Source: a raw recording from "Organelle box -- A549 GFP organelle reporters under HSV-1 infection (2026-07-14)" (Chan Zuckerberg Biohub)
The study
Live A549 human lung adenocarcinoma cells, each well carrying one GFP-tagged organelle marker, are left uninfected or given mCherry-tagged herpes simplex virus 1 (HSV-1) at MOI 3 and imaged on a spinning-disk confocal. The collection allows organelle markers to be compared with and without infection.

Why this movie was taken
It is one of 32 infected fields for this marker (wells C4, D4), alongside 18 uninfected fields (A4, B4); it was not chosen for what it shows. Top left: GFP-MAP1LC3B, an autophagosome marker (maximum projection, which may not span the whole cell depth). Top right: label-free phase, one plane. Bottom left: viral mCherry, which fills infected cells, one plane. Bottom right: Hoechst (DNA), one plane. Six frames, at 0, 3, 6, 9, 12 and 15 h after virus addition; 0.351 µm per pixel. Fluorescence is shown at gamma 0.7 with fixed contrast; the brightest parts can saturate. Bleaching, drift and focus are uncorrected. Cells can move, divide or detach unseen between frames.

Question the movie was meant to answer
Do the GFP-MAP1LC3B signal, cell shape, nuclei and viral mCherry change over 15 h after virus addition, and if so when and in which cells?

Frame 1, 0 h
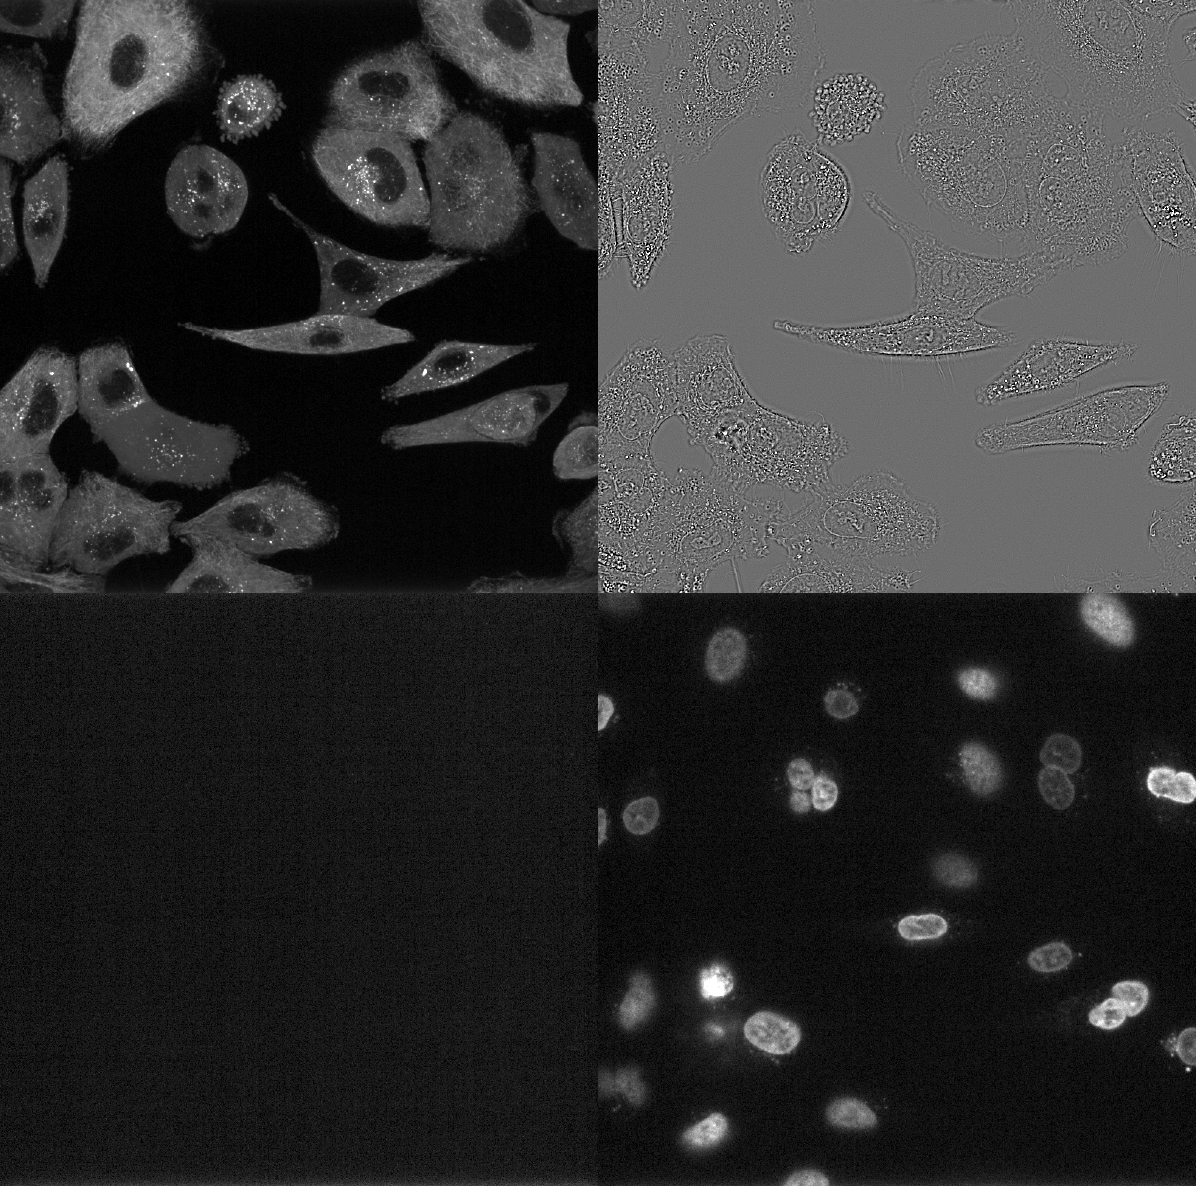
These are A549 lung epithelial cells carrying GFP-MAP1LC3B, a readout of autophagy. Unlipidated LC3 is soluble; when autophagy is triggered, LC3 is coupled to phosphatidylethanolamine on growing autophagosome membranes and gathers into puncta. Those vesicles then fuse with lysosomes, where acid quenches GFP, so puncta reflect the balance between formation and clearance. In other work, HSV-1 provokes this pathway but also blocks it, partly through ICP34.5 binding Beclin 1. The movie asks how that contest looks as viral genes, reported by mCherry, switch on.

At 0 h no cell shows mCherry above background, as expected before viral expression, although this cannot show whether virions have already bound or entered. Most cells are spread or spindle-shaped and attached, with diffuse cytosolic LC3, mostly dimmer nuclei, and a variable number of puncta, often clustered beside the nucleus. This is probably basal autophagy, though some puncta could be protein aggregates.

The population is already uneven. One small, rounded, blebbed cell is rich in puncta, another rounded cell has a three-lobed or multiple nucleus, several others have paired or lobed nuclei, and one nucleus in the lower-left group is compact and intensely Hoechst-bright. These abnormalities precede detectable viral expression, so similar cells later cannot automatically be blamed on HSV-1.

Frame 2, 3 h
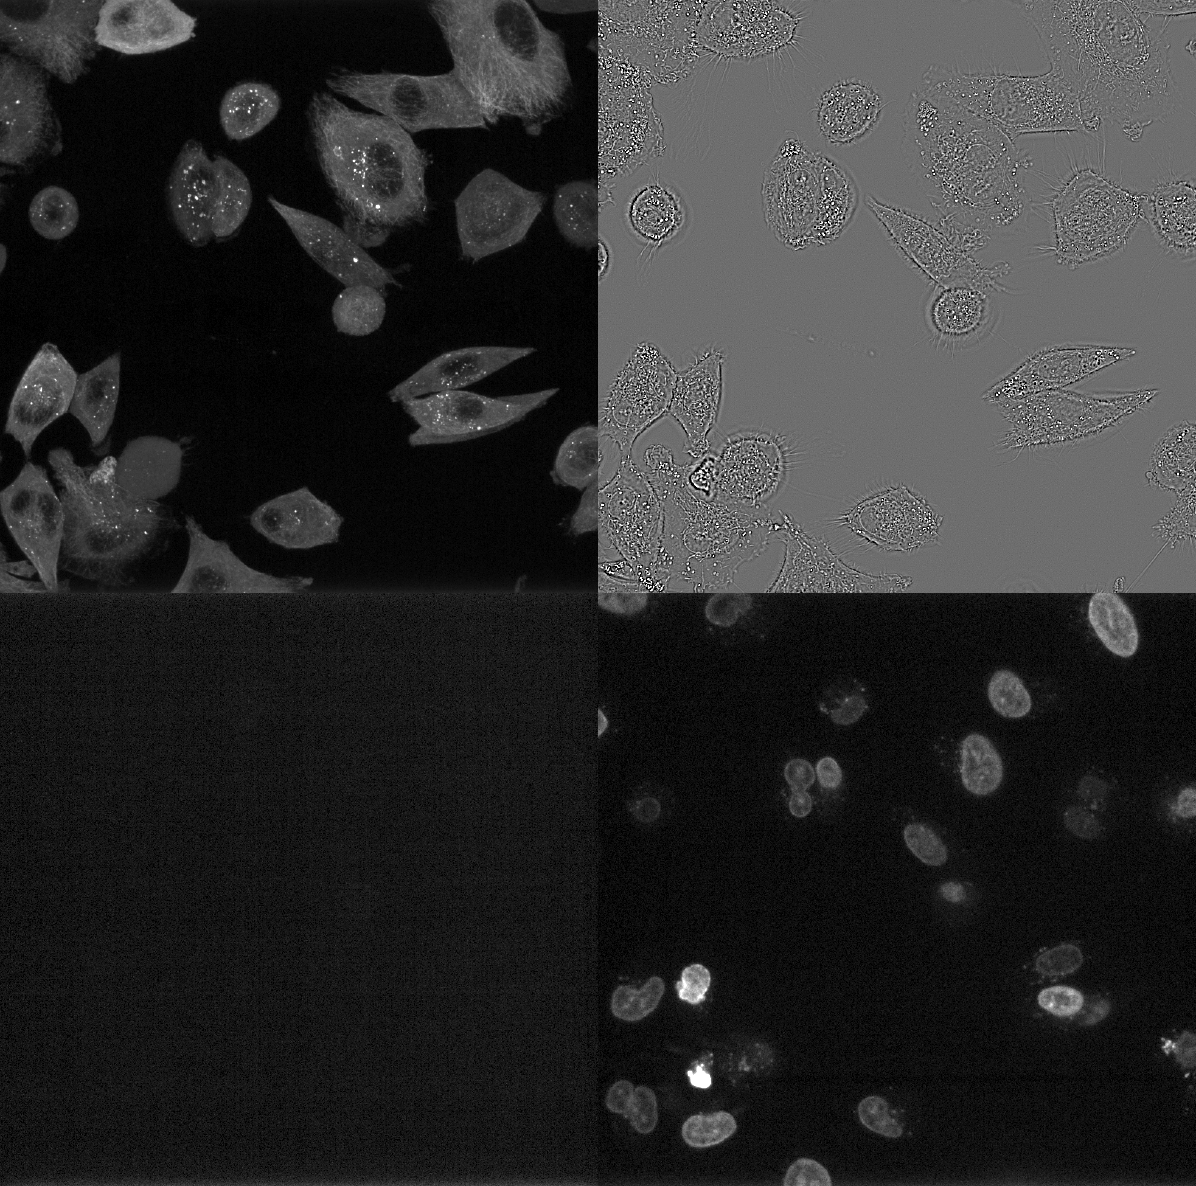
Many cells have pulled in their edges and partly lost their neighbours, before any clear viral mCherry; at most the rounded central cell carries a trace. Cells now cover about 31% of the field, down from 43%. The binucleate cell right of centre has shrunk into a polygon fringed by what look like retraction fibres, the upper-left spindle has rounded, and a second rounded cell sits where the long central spindle was. Their nuclei show no condensed mitotic chromosomes, so this is probably loss of adhesion and contraction rather than division. A second field of this well retracts similarly, whereas three uninfected fields spread further over the same 3 h. That points to the inoculum or virus rather than ordinary motility, although a field from another infected well had hardly retracted. In other work, incoming vhs cuts host mRNAs early and lowers expression of integrin-adhesion genes (PMC7925104), but this movie cannot test that.

LC3 puncta thin out across much of the field, but uninfected fields show a smaller fall too, so this is not clearly viral. The rounded lower-left cell, apparently the puncta-bearing smooth cell of 0 h, has lost nearly all its puncta. The initially blebbed cell is smoother, so its blebbing was not terminal. An intensely Hoechst-bright, phase-dense body in the lower-left group is probably a corpse or debris. The compact nucleus noted earlier apparently persists above it in an attached cell.

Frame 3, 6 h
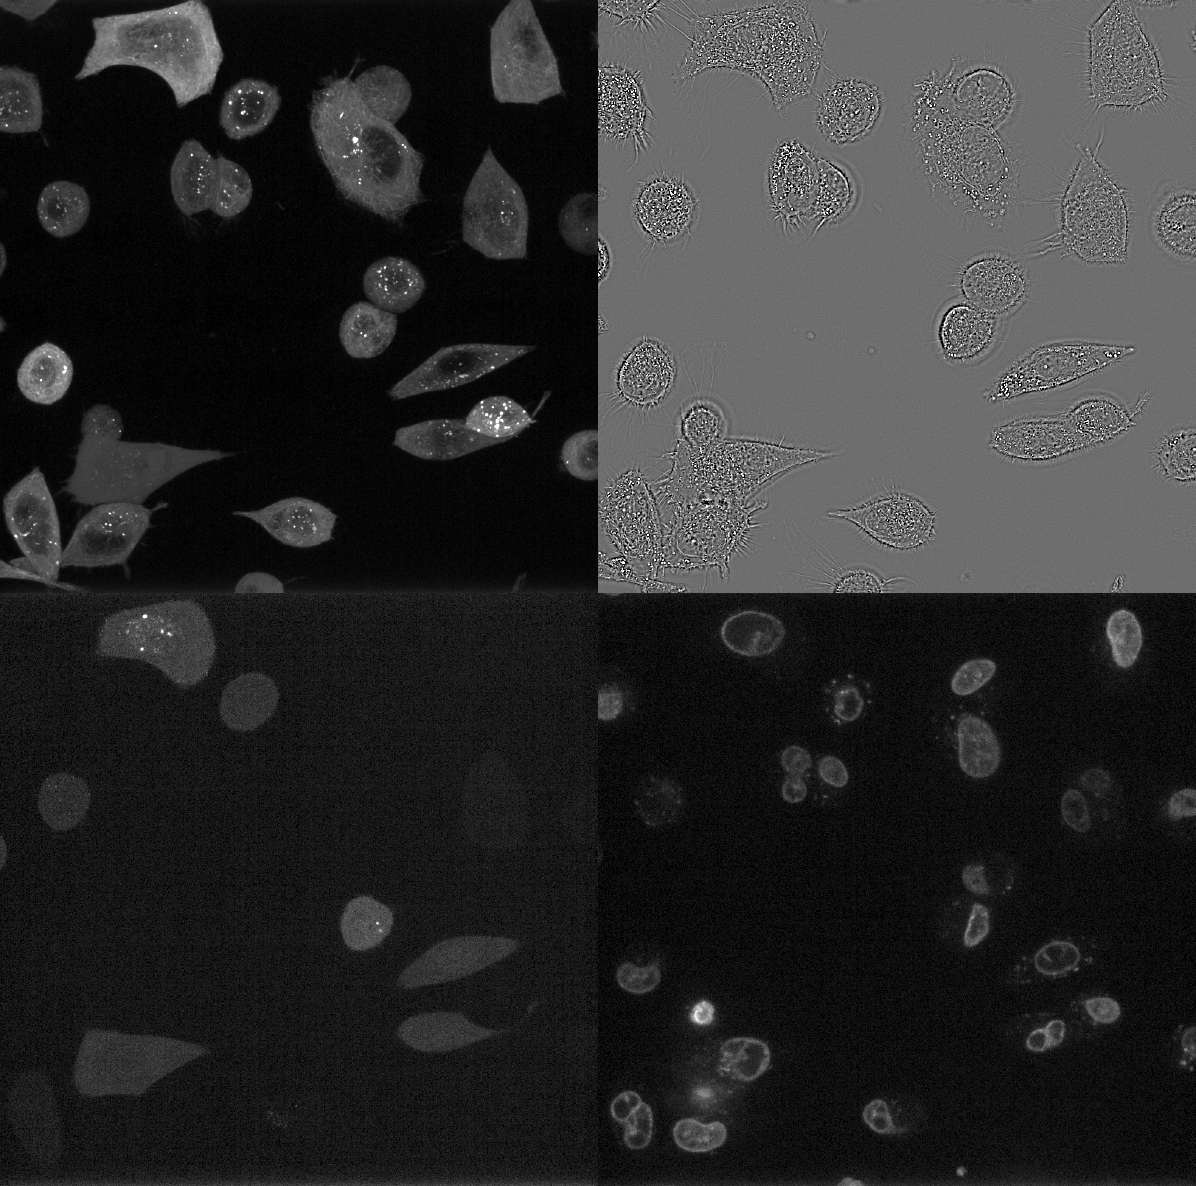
Viral gene expression has now become detectable, unevenly across the population. Seven cells within the field carry clear mCherry, the binucleate polygon and a lower-left binucleate cell are faint, and others remain negative. MOI 3 delivers uneven doses, so entry and expression probably differ in timing. The bright mCherry foci in the upper-left cell lie within its Hoechst outline, and the lower-central cell shows faint nuclear specks before its cytoplasm is clearly positive. Nuclear viral assemblies or tagged-protein aggregates are both possible.

Several positive nuclei, including those of the upper spindle and the triangular cell, now show Hoechst-stained rims around a darker interior. This fits host chromatin displaced by viral replication compartments, as described in other HSV-1 infections (PMC5473834). About a quarter of measurable nuclei are hollow, against at most 3% in three uninfected fields at this time. Some mCherry-negative nuclei look hollow too, so the reporter may lag infection.

Cells keep retracting, covering about 24% of the field while uninfected fields stay spread. Cell by cell, however, rounding does not track mCherry: the smooth lower-left cell has apparently re-spread into a positive triangle, while a negative neighbour has rounded.

LC3 does not follow mCherry either. The positive triangle remains nearly smooth and the spindles keep puncta, while the most puncta-rich cell appears mCherry-negative.

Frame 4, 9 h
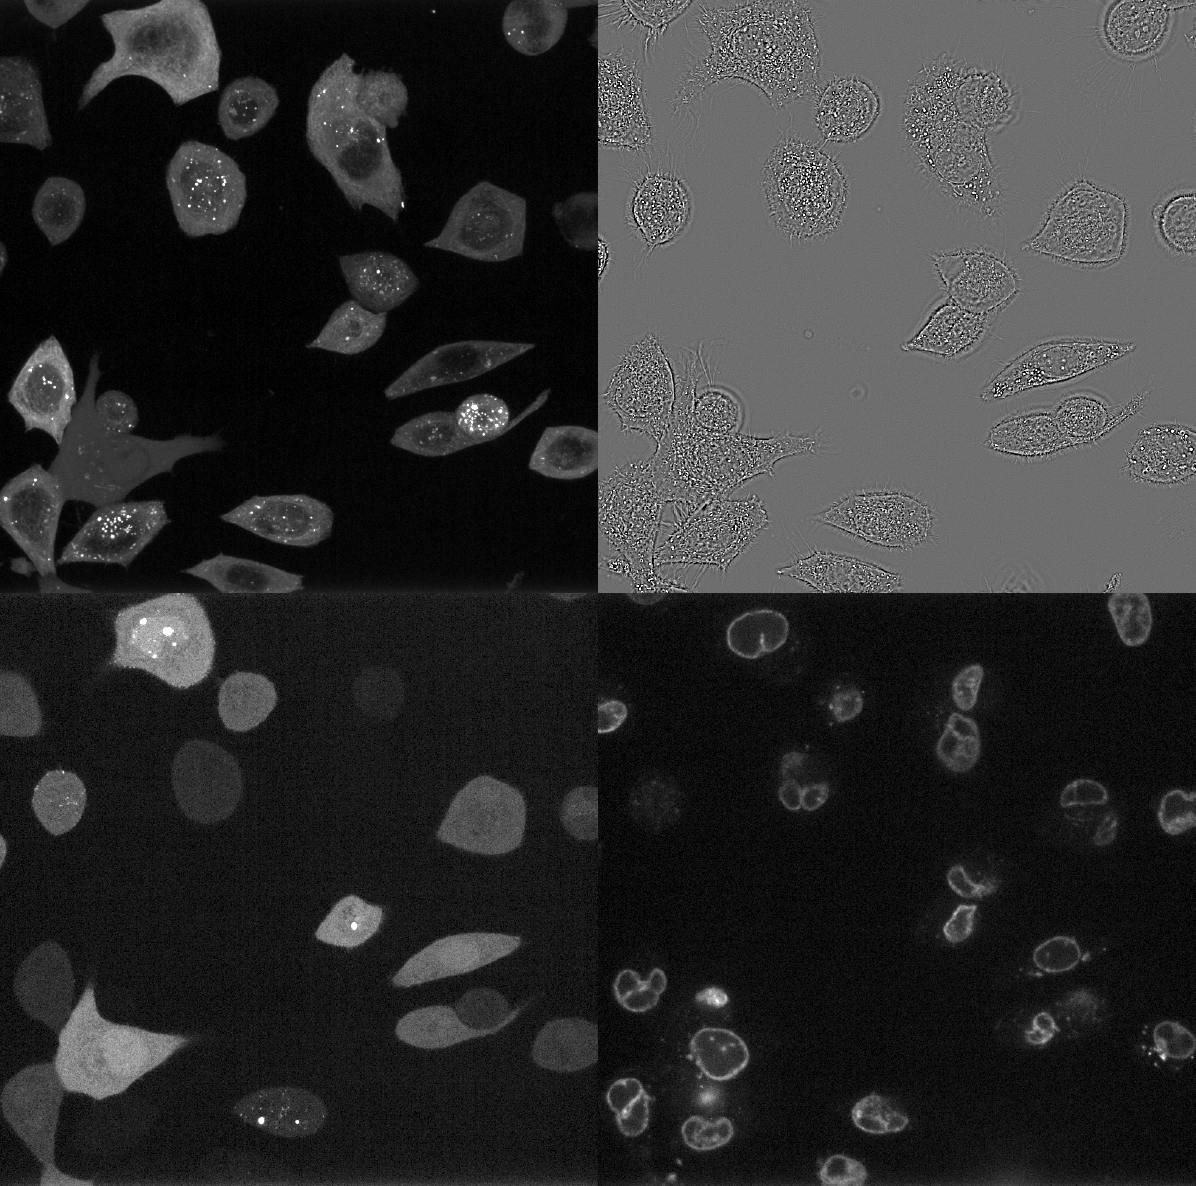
Viral expression has intensified and spread to most of the population. The upper-left cell, triangle and spindles are much brighter in mCherry, and the polygon, teardrop, oval cell and even the puncta-rich round cell are now positive, the last two faintly. This staggered onset fits variable dose or entry time. In the brightest cells mCherry is stronger over the nucleus, and the large foci in three cells fall within Hoechst outlines; nuclear viral assemblies are a guess.

The triangle's nucleus has enlarged and cleared to a thin rim, as expected if replication compartments are expanding. Cleared patches also mark nuclei with no visible mCherry, in the large crescent-shaped cell and the upper cell of the central pair. Uninfected fields have almost no such nuclei, so these cells are probably infected with the reporter lagging.

Some rounded cells, including newly positive ones, have re-spread, so expression is compatible with adhesion. The cleft upper pair again forms one three-nucleus oval. The same three nuclei shared one outline at 0 h, so a constricted multinucleate cell relaxing, or two overlapping cells closing up, fits better than new fusion.

LC3 puncta have increased in the oval and a lower-left cell with little mCherry, while the upper-left cell is mostly diffuse. Viral suppression of autophagy is possible, but the triangle was smooth before expression.

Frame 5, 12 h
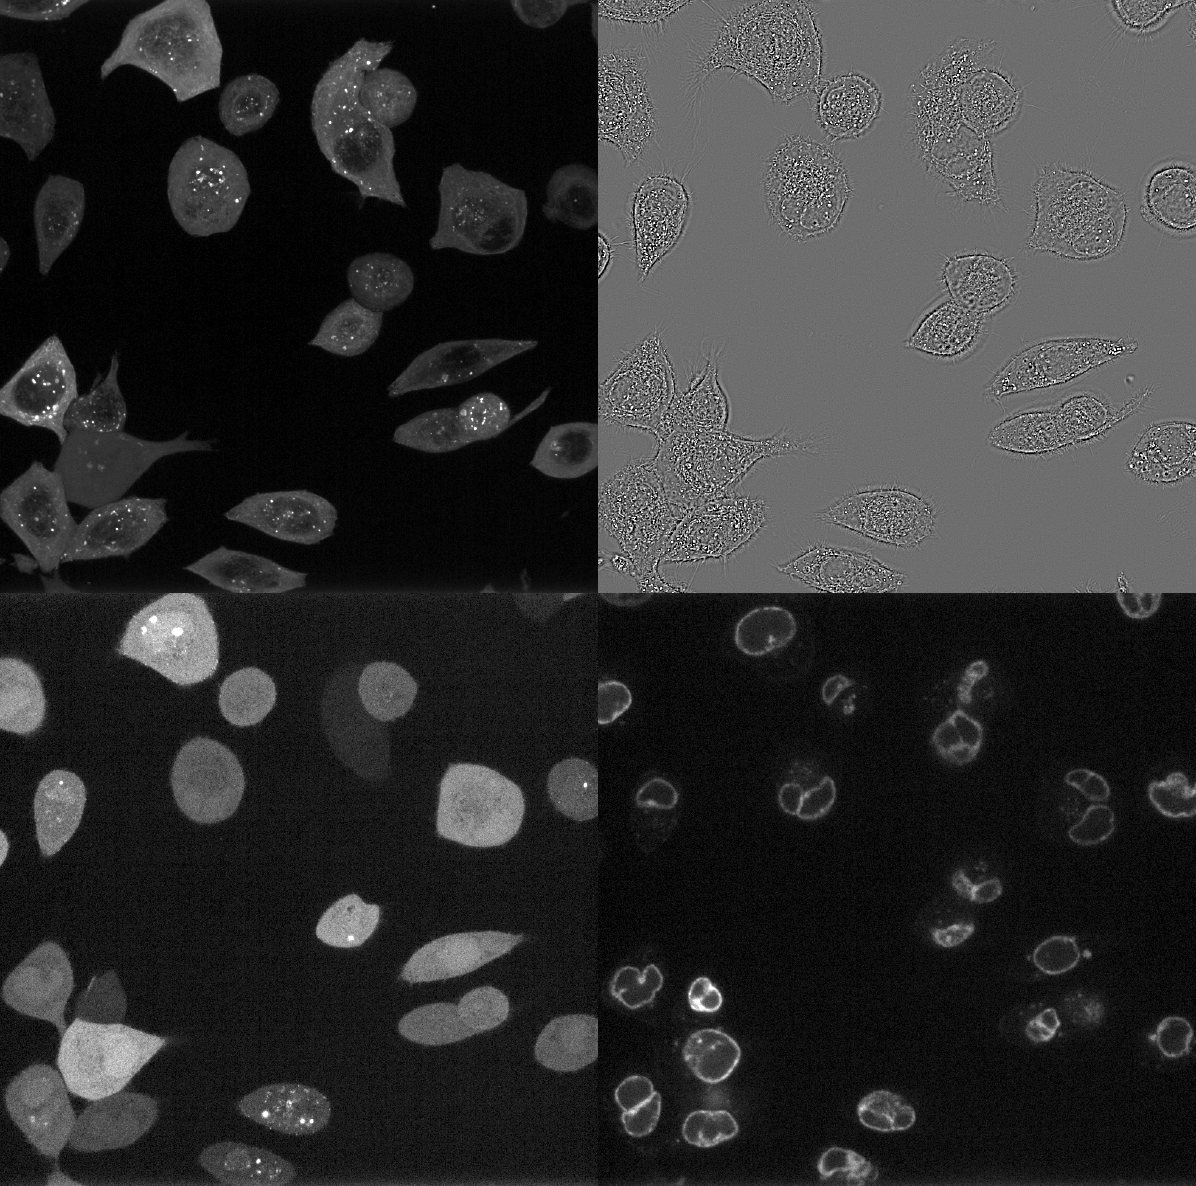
Viral expression has now reached almost every cell, though late starters remain far behind. The binucleate polygon has brightened strongly in mCherry, the puncta-rich round cell now matches its spindle neighbour, and the crescent-shaped cell at upper right is just becoming positive. This continued stagger fits variable dose or entry time, but secondary spread is possible by 12 h.

The small cell above the triangle has spread and become faintly mCherry-positive, while its compact nucleus has opened into a lobed, rimmed one. Its early compaction was therefore not terminal. The triangle has lost its upward arm beside it, yet most infected cells stay attached, without population-wide rounding.

LC3 responses diverge. Puncta dim or thin out in the puncta-rich round cell and a lower-left cell as mCherry rises, but increase in the crescent, the polygon and the already bright upper-left cell. The upper-left cell's gain weakens my suggestion of simple viral suppression; formation and clearance probably shift differently between cells.

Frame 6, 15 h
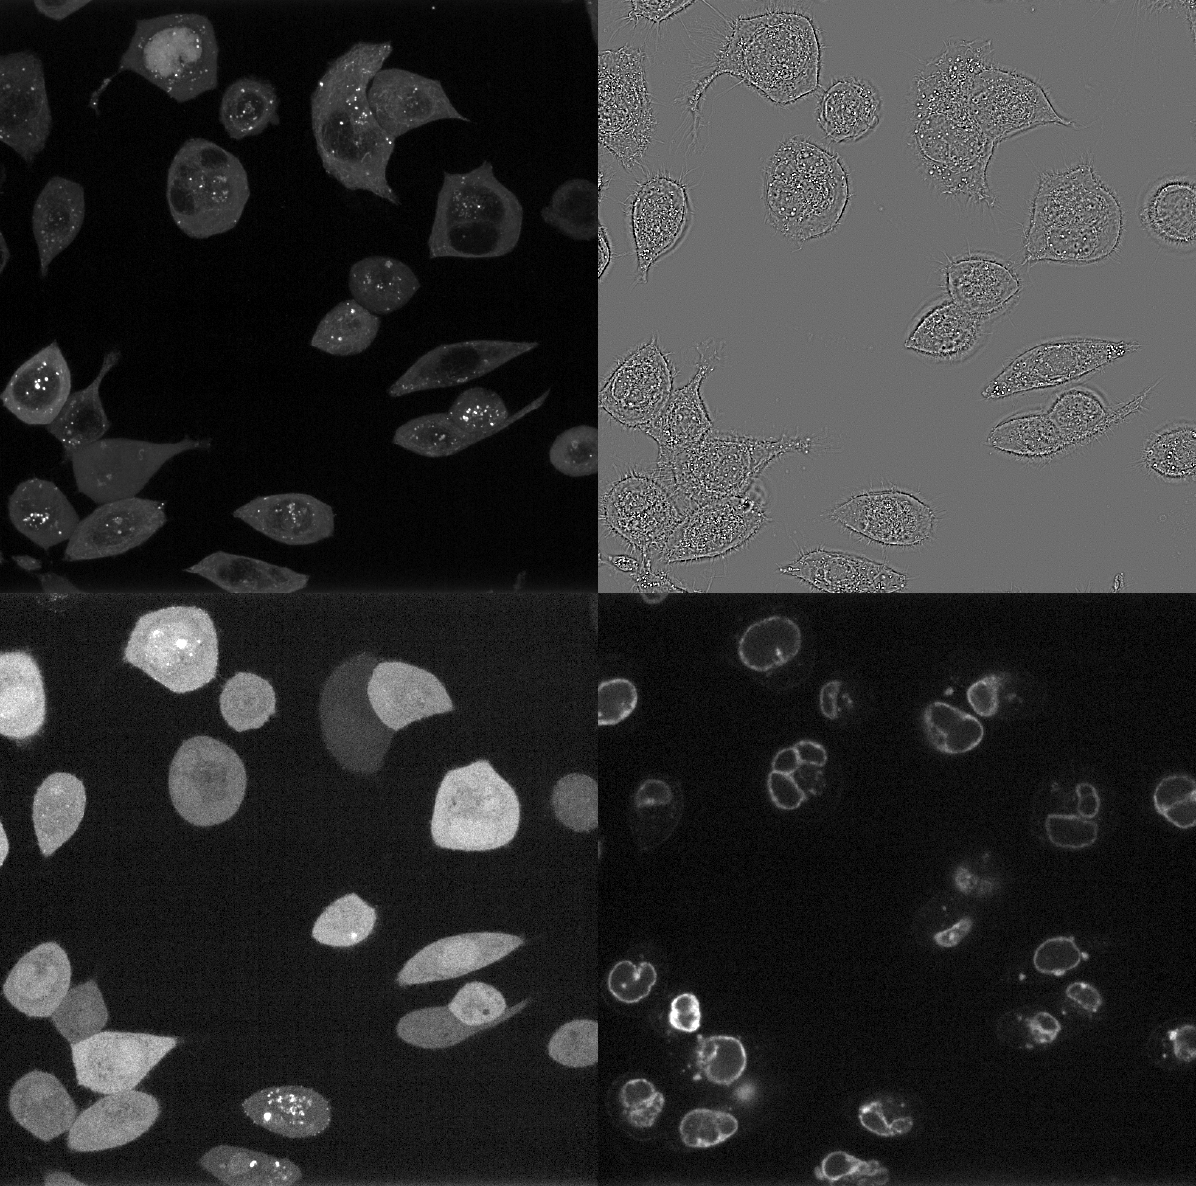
One infected cell changes where its LC3 lies. In the upper-left cell, LC3 has become brightest over the Hoechst-rimmed nucleus, mainly because the diffuse cytoplasmic signal has fallen sharply, while small cytoplasmic puncta remain. GFP-LC3 can be held in the nucleus in other cell types, where it exchanges only slowly with the cytoplasm (PMC2843706), so nuclear retention during cytoplasmic loss, import, or altered nuclear permeability could be responsible. The cell keeps its bright mCherry, so general rupture is unlikely. LC3 also leaves clear dark areas over the nuclei in the oval cell and polygon, but LC3-poor nuclei were the rule at 0 h and in uninfected fields. The oval's dark areas probably return as less cytoplasm overlies its nuclei, rather than by a new viral redistribution.

Viral expression is still rising in late starters: the puncta-rich round cell has overtaken its spindle neighbour, yet keeps some puncta. The crescent's partner has brightened and spread into a point, and the crescent's nucleus has cleared to a rim while its mCherry is still weak. The upper cell of the central pair remains mCherry-negative despite touching a bright neighbour, and also has puncta, as uninfected cells do, so puncta alone do not report infection.

Most infected cells remain attached, although two lower-left cells have rounded. The small cell's nucleus still shows two cleared lobes inside a thick, Hoechst-bright rim, so its remodelling has persisted.

